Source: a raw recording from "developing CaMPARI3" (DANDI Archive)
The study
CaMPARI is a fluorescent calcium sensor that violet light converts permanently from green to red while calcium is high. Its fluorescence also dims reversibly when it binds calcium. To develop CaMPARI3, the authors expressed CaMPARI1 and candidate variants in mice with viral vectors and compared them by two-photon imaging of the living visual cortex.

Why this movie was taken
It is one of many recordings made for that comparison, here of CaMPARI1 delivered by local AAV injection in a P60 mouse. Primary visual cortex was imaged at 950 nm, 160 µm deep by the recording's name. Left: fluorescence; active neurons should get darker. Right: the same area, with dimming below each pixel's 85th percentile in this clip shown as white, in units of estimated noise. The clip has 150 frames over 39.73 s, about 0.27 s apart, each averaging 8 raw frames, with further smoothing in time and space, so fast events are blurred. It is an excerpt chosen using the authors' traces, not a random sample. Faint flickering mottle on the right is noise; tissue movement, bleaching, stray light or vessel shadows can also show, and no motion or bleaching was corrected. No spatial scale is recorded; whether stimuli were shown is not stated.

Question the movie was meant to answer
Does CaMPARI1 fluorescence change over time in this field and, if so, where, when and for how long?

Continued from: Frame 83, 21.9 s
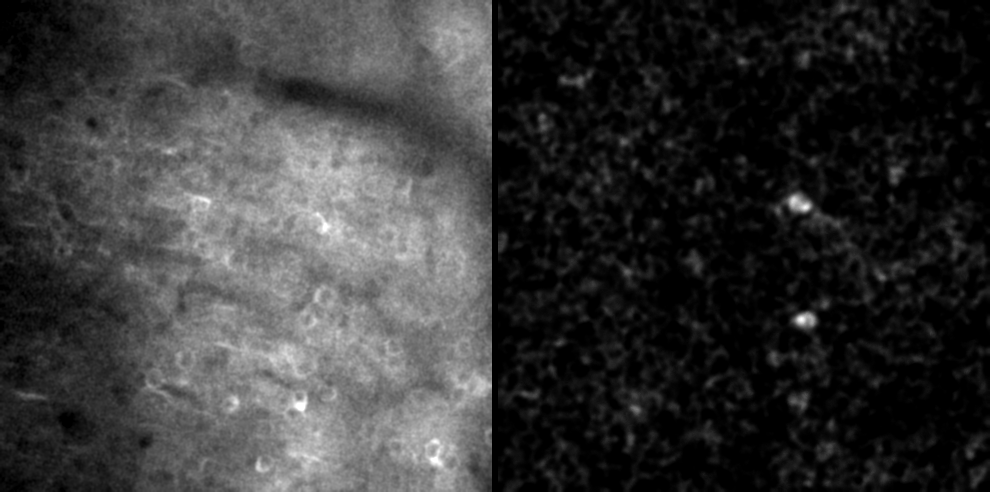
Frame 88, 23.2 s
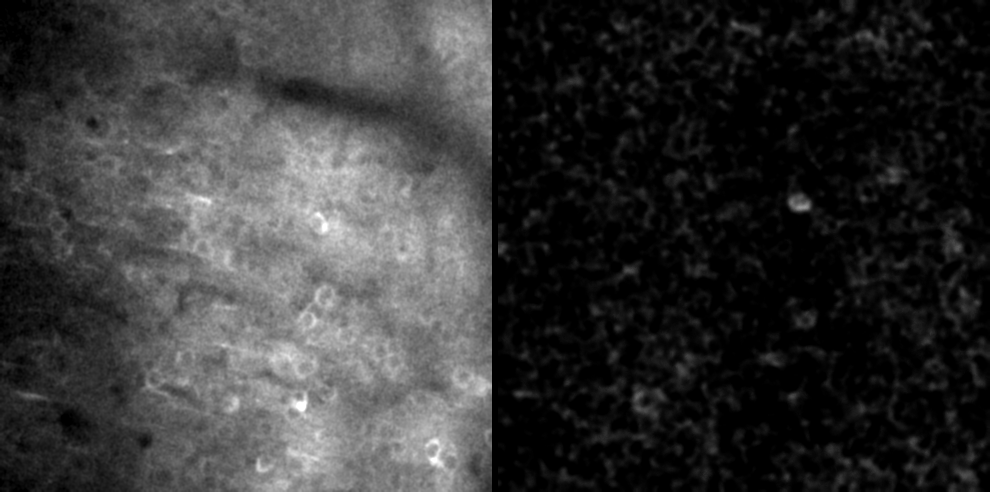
The lower mid-field neuron has cleared most of its calcium. Its dimming falls quickly from 10% to under 8% between 21.9 and 22.4 s, then more slowly to about 5% at 23.2 s, leaving only a faint ring of loss about 6 s after onset. The labelled ring strengthens in the same place, which supports a reversible release of calcium by cytoplasmic sensor; extrusion slowing as calcium nears rest, or slow unbinding, could give the tail.

The upper member of the bright pair reaches its deepest loss, about 12%, at 22.1–22.4 s, then eases to about 9% as a ring or crescent by 23.2 s. A shorter bout of firing followed by clearance would do this. Its own ring refills over the same period while the touching partner does not change, so a return to focus is less likely. The faint oblique line disperses by about 22.7 s, leaving its identity as a dendrite unsupported.

A broad, faint ring of loss persists in the dimmer flank, about 5% deep, over the pale cell body that dimmed earlier. Diffuse lateral dimming grows slightly, too weak to separate calcium from brightness.

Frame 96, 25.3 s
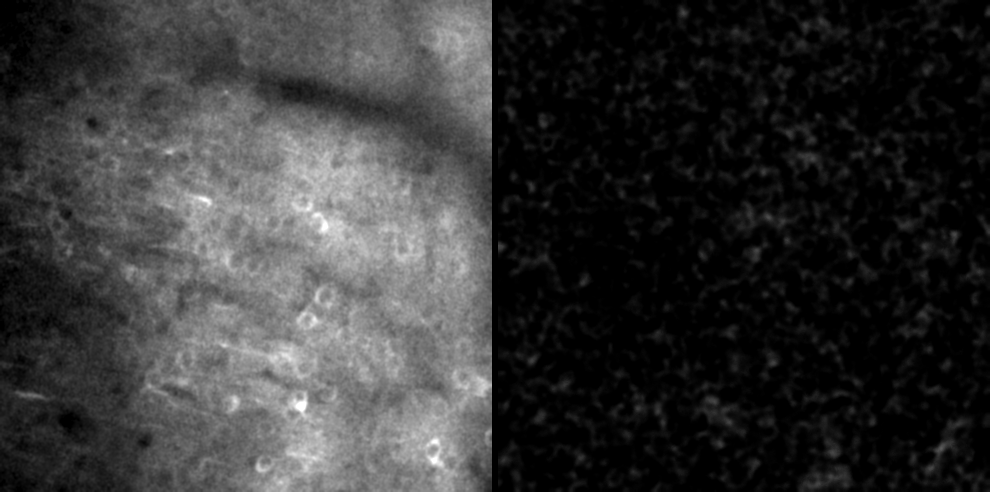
The lower mid-field neuron completes its calcium recovery. Its faint ring of loss sinks into noise by about 24.0 s, and its fluorescence, then still about 3% low, regains reference by about 25.3 s, some 8 s after onset, with the labelled ring crisp in place. This full return fits sensor releasing calcium as pumps restore the resting level, and argues against lasting photoconversion or bleaching.

The upper member of the bright pair follows the same course. Its loss eases from about 9% to 5% at 24.0 s and under 2% by 25.1 s, and its labelled ring re-emerges where it was. It fell within a second and took about three to return, the shape expected of calcium entry and slower clearance, while its partner stayed steady. Displacement is not strictly excluded but has no independent support.

The flank patch also reaches reference by about 24.5 s, so three sites recover within roughly a second of one another. Diffuse lateral dimming outlasts them, then weakens by 25.1 s. A weak new loss appears beside the corner soma and another at the tissue's lower edge, too early to interpret.

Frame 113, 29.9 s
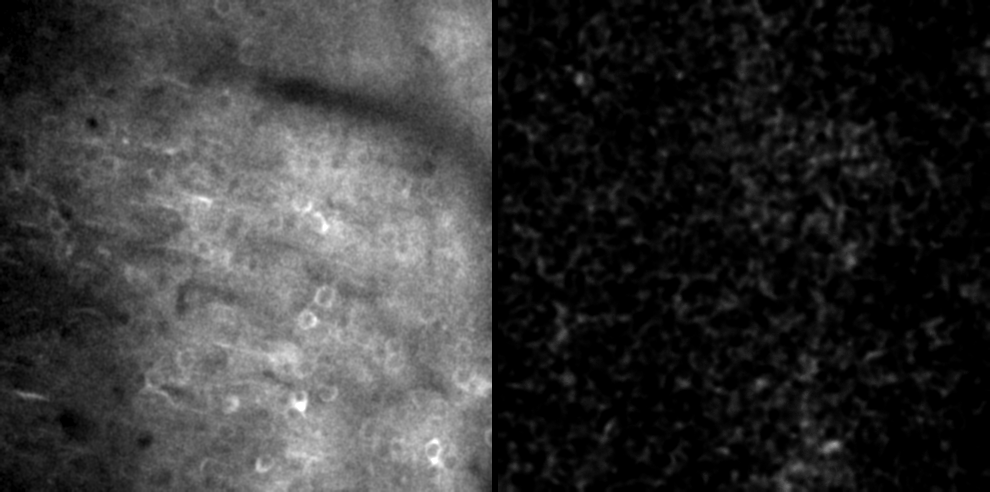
The limb beside the corner soma dims for a third time, probably another calcium rise in that adjoining structure. The weak loss seen at 25.3 s gathers on the cell's lateral and lower margin, peaks around 26.9 s and has lost about half of its strength by 28.3–28.8 s. Calcium entry and clearance could take this long, and the loss repeats the elongated outline of the 13–16 s spell while the main ring stays bright. Repeated movement of one edge would also trace that outline, but nearby cells show no matching shift.

By 28.3 s almost all of the field sits at reference, including the lower mid-field soma and the bright pair, so neither has detectably resumed firing. Faint dimming then spreads from 29.1 s, strongest at 29.9 s in a broad strip from the tissue beyond the vessel to the lower edge. Because it crosses the vessel region and fits no cell outline, a brightness drop is likelier than neuropil calcium. A small focus near the lower edge stands out by 29.9 s, too new and too poorly matched to a labelled soma to call calcium.

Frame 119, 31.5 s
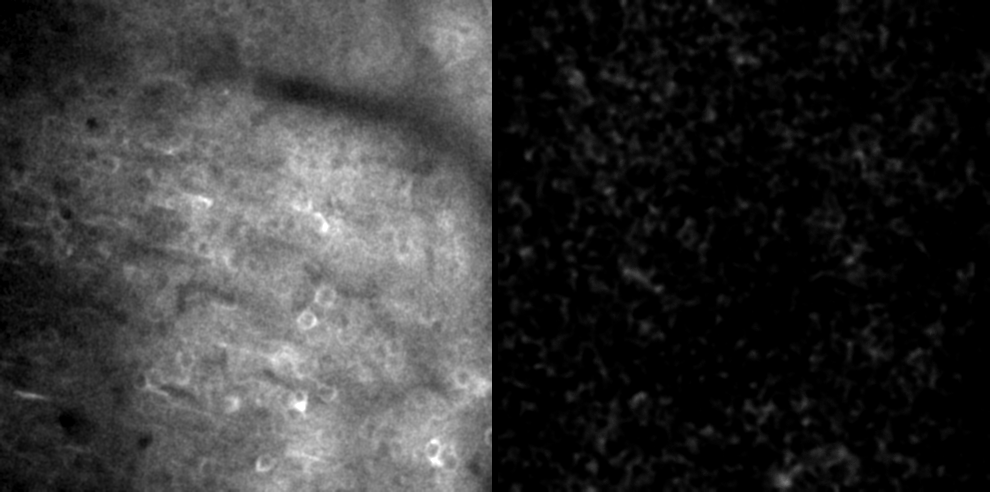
The flank cell probably starts a third calcium episode. A small focus appears at 30.4 s and lengthens into a short oblique line by 31.5 s, exactly where the labelled clump dimmed before; its fluorescence falls from about 2% to 6% below reference. The line shape suggests that part of this soma or of a stout process responds. The clump's own fading argues that labelled cytoplasm, more than the dark vessel-like streak nearby, is changing.

The neuropil shows no lasting response: the broad faint dimming breaks up from 30.4 s and has largely cleared from the central tissue by 31.5 s. It was only about 2% deep and ignored cell outlines, which fits returning brightness better than many cells extruding calcium together. Both mid-field somata stay at reference with rings in place, so neither has detectably resumed firing.

The focus near the lower edge fades by about 30.9 s, but a neighbouring patch at the very edge strengthens by 30.4 s and persists, later joined by a faint arc. Local calcium is possible, though no clear soma lies beneath it and the loss is only a couple of percent.

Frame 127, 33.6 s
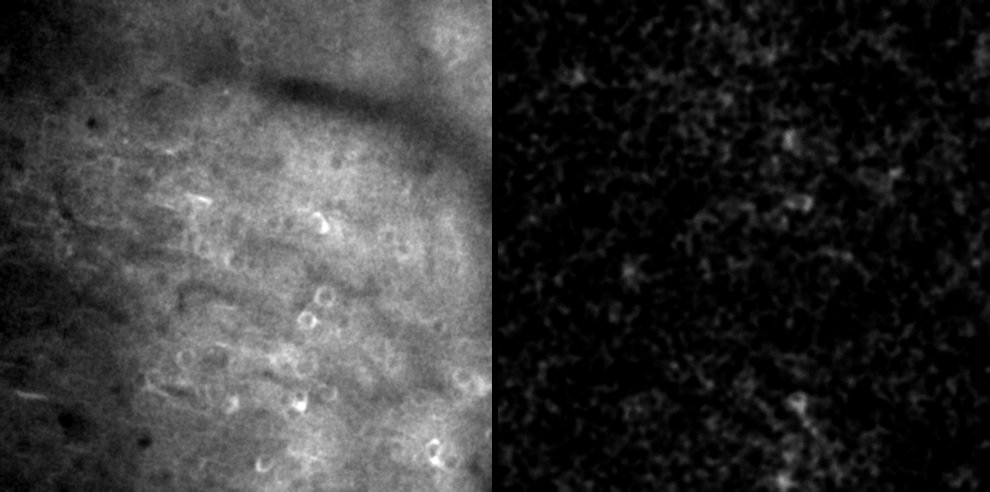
The upper member of the bright pair begins to dim again, probably a new calcium rise. It sits at or just above reference until 33.1 s and has lost about 6% by 33.6 s, its ring fading while its partner is unchanged. Much of the tissue also dims from 32.8 to 33.6 s. Because this wider loss is only about 2%, reaches beyond the vessel and follows no cell outlines, a brightness drop is likelier than neuropil calcium, and it cannot account for the single-cell losses.

Other local losses stand out above it. A small patch above the bright pair grows gradually from about 32.5 s to 6%; a calcium rise is possible, but no clear labelled soma lies beneath it. The flank clump stays 5–7% low, its line shrinking to a compact focus, so the elongated shape did not last. The very bright lower cell dims by about 3%, with a faint line toward the lower edge by 33.6 s; soma and dendrite could be gaining calcium, though the line is near noise.

The patch at the lower edge almost vanishes by 32.5 s and returns with the wider dimming, weakening the case for local calcium. Both mid-field neurons stay near reference.

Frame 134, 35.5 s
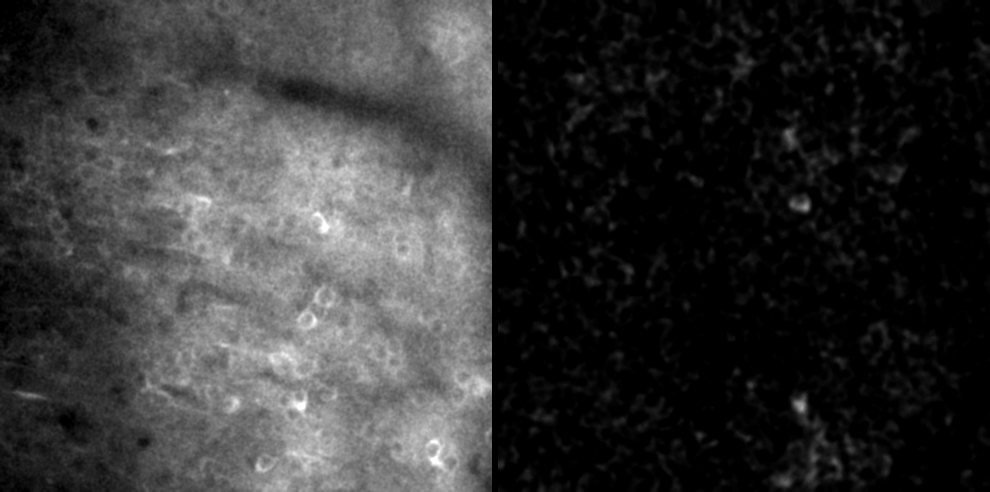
The upper member of the bright pair gains calcium and begins to clear it, repeating its response around 22 s. Its loss deepens quickly from 33.6 s to about 12% at 34.1–34.4 s as a soma-sized ring with a weaker centre, then eases to about 7–8% by 35.5 s. Burst firing followed by slower extrusion would give this fast-on, slow-off course in cytoplasmic sensor. The wider dimming clears from much of the tissue by 34.7 s, so a brightness drop cannot explain it. Its ring is only starting to return, so loss from the plane is not excluded, but its touching partner keeps full contrast throughout.

Other sites share the episode. The patch above the pair persists at about 7%, now some three seconds old and still without a clear soma. The very bright lower cell stays about 4% low, and the flank clump holds near 6.5% before easing. Several cells being dim at once could reflect common input. The line of loss at the bright lower cell gives way to diffuse dimming near the lower edge, leaving a dendrite unsupported. Both mid-field neurons stay close to reference.

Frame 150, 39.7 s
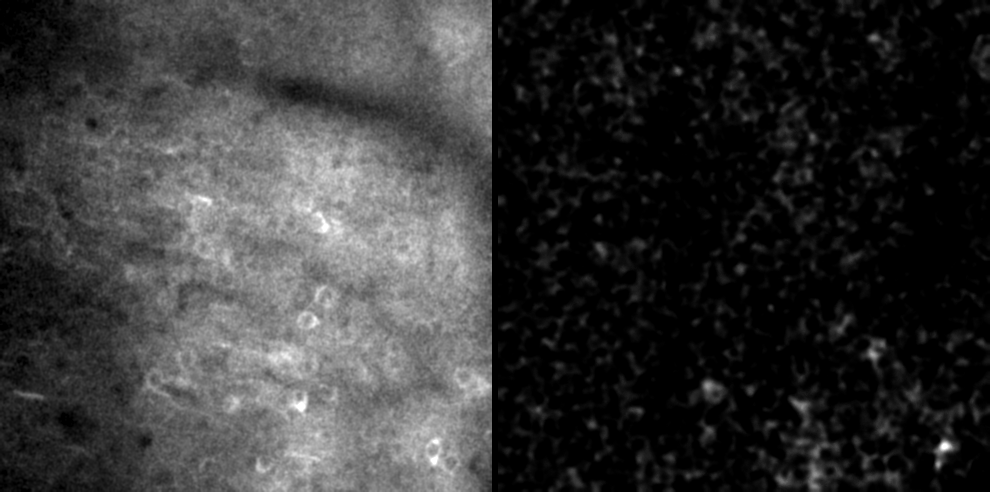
The upper member of the bright pair recovers slowly, still about 4% low at 36.8 s and near reference by about 38.4 s. Its whole episode lasts some 4–5 s, with a rapid fall and a slow return that fits calcium extrusion and sensor unbinding. The very bright lower cell recovers by about 37.3 s and the flank clump by about 36.5 s, so this group of cells ends its dim spell within about two seconds.

After a quiet spell, the limb beside the corner soma dims for the fourth time, from about 37.3 s to its deepest near 38.7 s, and stays dim to the end. The limb loses about 15% while the main ring changes by only 1–2%. A calcium rise in the same adjoining process or partly hidden cell explains the repeated outline; local displacement remains possible but no shift is measurable.

Diffuse dimming grows from the lower edge and reaches most of the field by 39.7 s, about 1% deep and more like falling brightness than neuropil calcium. Two soma-sized foci, one medial and one lateral in the lower tissue, reach 7–8% in the last second, well above it; they may be new calcium rises cut off by the end of the clip. The lower mid-field neuron stays within about 2% of reference.

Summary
These are probably layer 2/3 neurons whose cytoplasmic CaMPARI1 leaves many somata as rings within a glowing neuropil. When a neuron fires, calcium enters and binds calmodulin in the sensor, which dims reversibly; as calcium is buffered and extruded, fluorescence returns. Two neurons did this convincingly. The lower of two touching mid-field cells began dimming at about 17.1 s, reached 12% by 18.1 s and 21% at 20.3 s, and was back at reference by about 25.3 s, while its neighbour was largely unaffected. The upper member of the bright pair lost about 12% at 22.1–22.4 s and again at 34.1–34.4 s, falling within about a second and recovering over three to four, while its touching partner stayed steady. A flank cell (12% at 8.5 s, about 7% twice later), a flank neurite (14% at 9.6 s) and a pale flank cell body (9% at 9.6 s) are further candidates. The corner soma dimmed once as a ring (6.7–8.0 s); a limb beside it dimmed four times. The field moved sideways by only about a hundredth of a soma's width and ring contrasts did not change together, so movement is a weak explanation for most of these losses, though a small local depth change cannot be excluded.

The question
Yes: CaMPARI1 fluorescence changes in this field, mostly as local dimming of single somata or processes by 4–21% for about 2–8 s. The clearest case is the lower mid-field neuron: at 18.1 s it stands out alone beside its neighbour, and by 25.3 s its ring is restored. The whole field also rises and falls by 2–3%, for example low at 7, 18–22 and 30 s. This loss is nearly the same fraction in labelled tissue and over the vessel, so changing brightness is likelier than neuropil calcium, though a population signal is not excluded. Lateral tissue instead brightens slowly through the clip, so its early dimness is not an event. The same kind of reversible loss in some neurons has been reported at 950 nm during visual stimulation (PMC9871923). With stimuli unknown and the excerpt selected, dimming here cannot be linked to spikes, nor its frequency estimated.

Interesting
1. The lower mid-field neuron dims in two steps about two seconds apart, then recovers over roughly 4–5 s. Renewed firing could add the second step, with slow extrusion or sensor unbinding shaping the recovery; CaMPARI1 unbinds calcium more slowly than CaMPARI2 (PMC6202339). I am confident of the steps, less of their cause. Simultaneous cell-attached recording would separate firing from sensor kinetics.

2. Several cells dim in the same periods, about 5–12, 17–25 and 33–37 s, beyond what shifting their records in time at random would give, and these periods overlap the field's dimmer phases. Common input or brain state could do this, but the cells were picked because they dimmed and the clip is short, so confidence is moderate. A longer recording, with a calcium-insensitive label to measure brightness and depth, could test it.

3. A limb beside the corner soma dims four times with nearly the same outline, by about 10–15%, while the main ring stays bright. A neighbouring process or partly hidden soma with its own calcium is the likeliest reading; repeated local movement is weaker because nothing nearby shifts. Fast volumetric imaging with a calcium-insensitive label would distinguish them.

